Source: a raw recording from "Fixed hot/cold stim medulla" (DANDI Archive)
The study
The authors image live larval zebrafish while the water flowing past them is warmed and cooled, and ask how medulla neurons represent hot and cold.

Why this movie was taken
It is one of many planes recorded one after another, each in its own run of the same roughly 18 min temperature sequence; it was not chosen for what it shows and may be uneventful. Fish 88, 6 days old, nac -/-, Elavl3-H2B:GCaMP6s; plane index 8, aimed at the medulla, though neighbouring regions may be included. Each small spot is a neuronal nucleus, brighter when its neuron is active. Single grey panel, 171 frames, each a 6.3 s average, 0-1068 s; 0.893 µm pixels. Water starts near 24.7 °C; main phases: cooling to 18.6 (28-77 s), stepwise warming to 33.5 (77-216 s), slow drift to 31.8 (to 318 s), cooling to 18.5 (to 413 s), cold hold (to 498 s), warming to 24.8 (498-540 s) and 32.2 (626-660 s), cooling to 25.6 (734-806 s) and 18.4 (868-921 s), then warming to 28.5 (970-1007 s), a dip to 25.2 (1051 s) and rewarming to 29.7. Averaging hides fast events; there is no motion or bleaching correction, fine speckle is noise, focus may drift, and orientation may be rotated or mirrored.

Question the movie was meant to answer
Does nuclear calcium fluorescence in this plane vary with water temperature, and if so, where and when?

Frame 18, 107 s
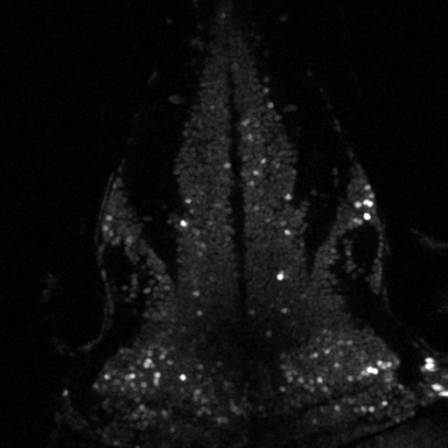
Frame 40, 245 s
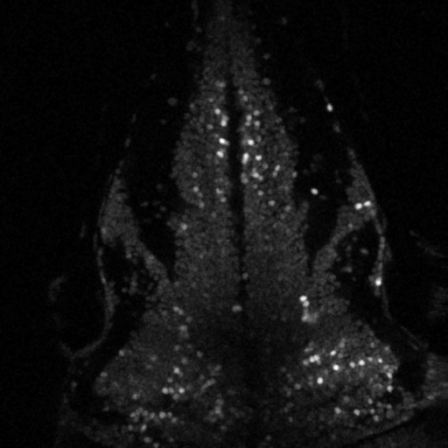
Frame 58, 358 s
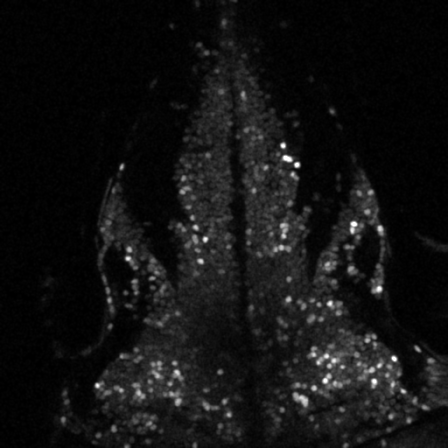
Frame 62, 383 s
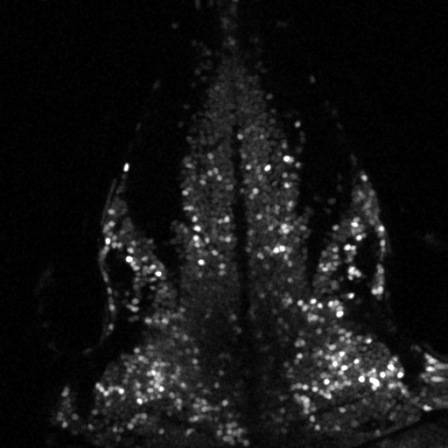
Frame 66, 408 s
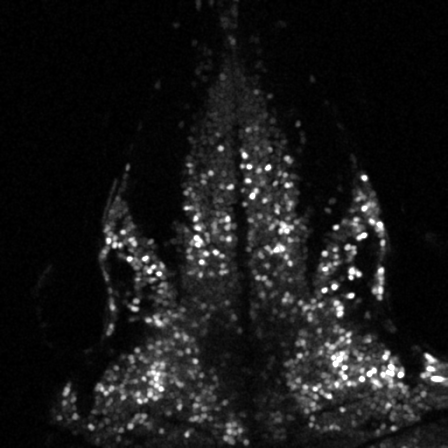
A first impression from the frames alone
A single medulla neuron that may fire specifically when water rewarms out of cold. A nucleus at what looks like the same site is bright at 107 and 119 s, again at 528 and 547 s, and a spot lies within a few pixels at 1005 s. These are the three rewarmings from about 18.5 °C. It is not conspicuous at 578-635 s (steady 25 °C and the start of heating) or at 666 s (end of heating to 32 °C), and only a faint spot is present at 239 s. If it is one cell, it reports neither warmth nor heating in general, but return from cold, such as relief or rebound after cold inhibition. That would be a more specific code than warm or cold. The earlier notes treated these appearances separately. Limits: 534 and 1005 s coincide with bursts, and focus follows temperature, so rewarming frames may share a depth that exposes this cell.

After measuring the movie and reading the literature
A hindbrain neuron that signals rewarming from cold
In one recording of one larval zebrafish, a hindbrain neuron lit up in all three rewarmings from about 18 °C and only weakly or not at all in four warmings of similar speed that began at 24 °C or above, and focus changes do not explain it.

The test that would establish a 'relief' or 'rebound' code, equal warming steps from several starting temperatures with and without prior cold, cannot be run here, and the test for a dedicated class came out against it. What stands is a tuning seen in one site, one run and one fish.

The spots noted by the first reader fall on one registered site, about (279,280). It lights up in 3 of 3 warmings from about 18.5 °C (0.73, 0.66, 0.69 in linear units; median 0.036, sigma 0.031) and strongly in 0 of 4 warmings from 24 °C or above (0.10, 0.09, 0.19, 0.03; the last is truncated). A tighter region gives the same contrast. The 653 s response is real or blur: a heating-responsive nucleus sits at nearly this position one plane away. The spot may be two overlapping nuclei, and its upper edge picks up a cold-active neighbour.

Ramp rates overlap and the slowest ramp gives a full response, so rate alone fails. Cooling through 20-26 °C gives 0.01-0.08 and steady 25 °C about 0.02, so absolute temperature alone fails. Focus moves with temperature, but texture-matched frames outside the rewarmings give 0.01-0.19 against 0.21-0.77. In events 2 and 3 the cell rises before the field-wide bursts, and event 1 has none. Averaging to 6.3 s blurs onsets and hides fast events but cannot create a response that spans five or more frames in each of three events. This is a single plane, not a projection, and the whole run was measured, not an excerpt. Display clipping only lowers the peaks.

Cause is untested. A memoryless low-range warming detector explains the data about as well as release from cold. The ramp at 136-160 s crosses 24-26 °C at only 0.04-0.06, which strains a fixed 20-26 °C band, but indicator lag or adaptation could account for it.

Replication is weak. The same cell was recovered in 0 of 5 other movies. Similar cells appear cleanly in 2 of 5, both from this fish; fish 92 has none and fish 73 has one unclear case. Across movies 8 of 3,611 nuclei pass, but an arbitrary trio of warmings gives 9.

No source paper was found. The nearest work opened is PMC10624821, where Drosophila thermosensory neurons show phasic ON/OFF responses. What is left as new is one vertebrate hindbrain example whose response depends on direction and starting temperature.

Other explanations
1. Low-range warming detector with no memory of cold, about 45%. Fits the fall past 26 °C in event 3. Somewhat against: the 136-160 s ramp crosses 24-26 °C, where the cold-start response peaks, at only 0.04-0.06; indicator lag or adaptation after the first response could explain that.
2. Release from cold inhibition, rebound or relief, about 35%. Fits, but inhibition is not visible since baseline equals background.
3. Broad heating cell, under 5%. Against: 0.03-0.19 in warm-start ramps against 0.66-0.73. For: the weak 653 s response, unless it is blur from a heating nucleus at nearly this xy in plane 9.
4. Focus, about 3%. Against: bright over a wide range of textures, dark in matched frames.
5. Movement or arousal, about 7%. Field bursts come after the rise, but no tail record exists, so a quiet motor state cannot be tested.
6. Different nuclei at the three times, about 5%. Against: the same site to about 1 px; two overlapping nuclei remain possible.

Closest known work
Nearest opened: PMC10624821 (passages read). Drosophila second-order thermosensory neurons include ON/OFF cells with fast-adapting responses at onset or offset of a thermal transient; TPN-IIIs track rate in either direction, largely independent of baseline. Same: phasic central response to temperature change. Left as new: one vertebrate hindbrain cell that is direction-selective, depends on starting temperature and does not scale with rate, in one run.

PMC9946826 (passages read): mouse cortex, transient and sustained cool, sustained warm and broadly tuned cells. The passages read describe no cell restricted to return from cold.

PMC5503995 (passages read): rat cortical EEG power changes with skin cooling and in the opposite direction with rewarming; not single cells.

PMC7443704 (opened): the search words returned no relevant passage.

PMC6078804 and PMC5026327: tried by id, not in the open collection.

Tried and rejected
A dedicated population: came out against. Under the strict criterion 8 of 3,611 nuclei favour the three cold-start warmings, but another trio (third cold-start, second and third hot ramps) gives 9 and the hot trio 4. A looser test gave 15-64 cells per movie against 7 or fewer for other trios, but it admits cells already active in cold. Circular-shift null: mean 0.095, maximum 2, against 2 passing in this movie, so it reaches the observed count.

Recovering the cell in planes 9 and 10 failed; plane 9 in the rewarmings matches the main plane only moderately (about 0.4-0.67 with the best main frames, lower in event 3), so that absence is not a clean negative. A contralateral nucleus, main (295,196) and plane 9 (297,197), favours the rewarmings in both runs but weakly: 68, 37, 72 against up to 34 in the main plane.

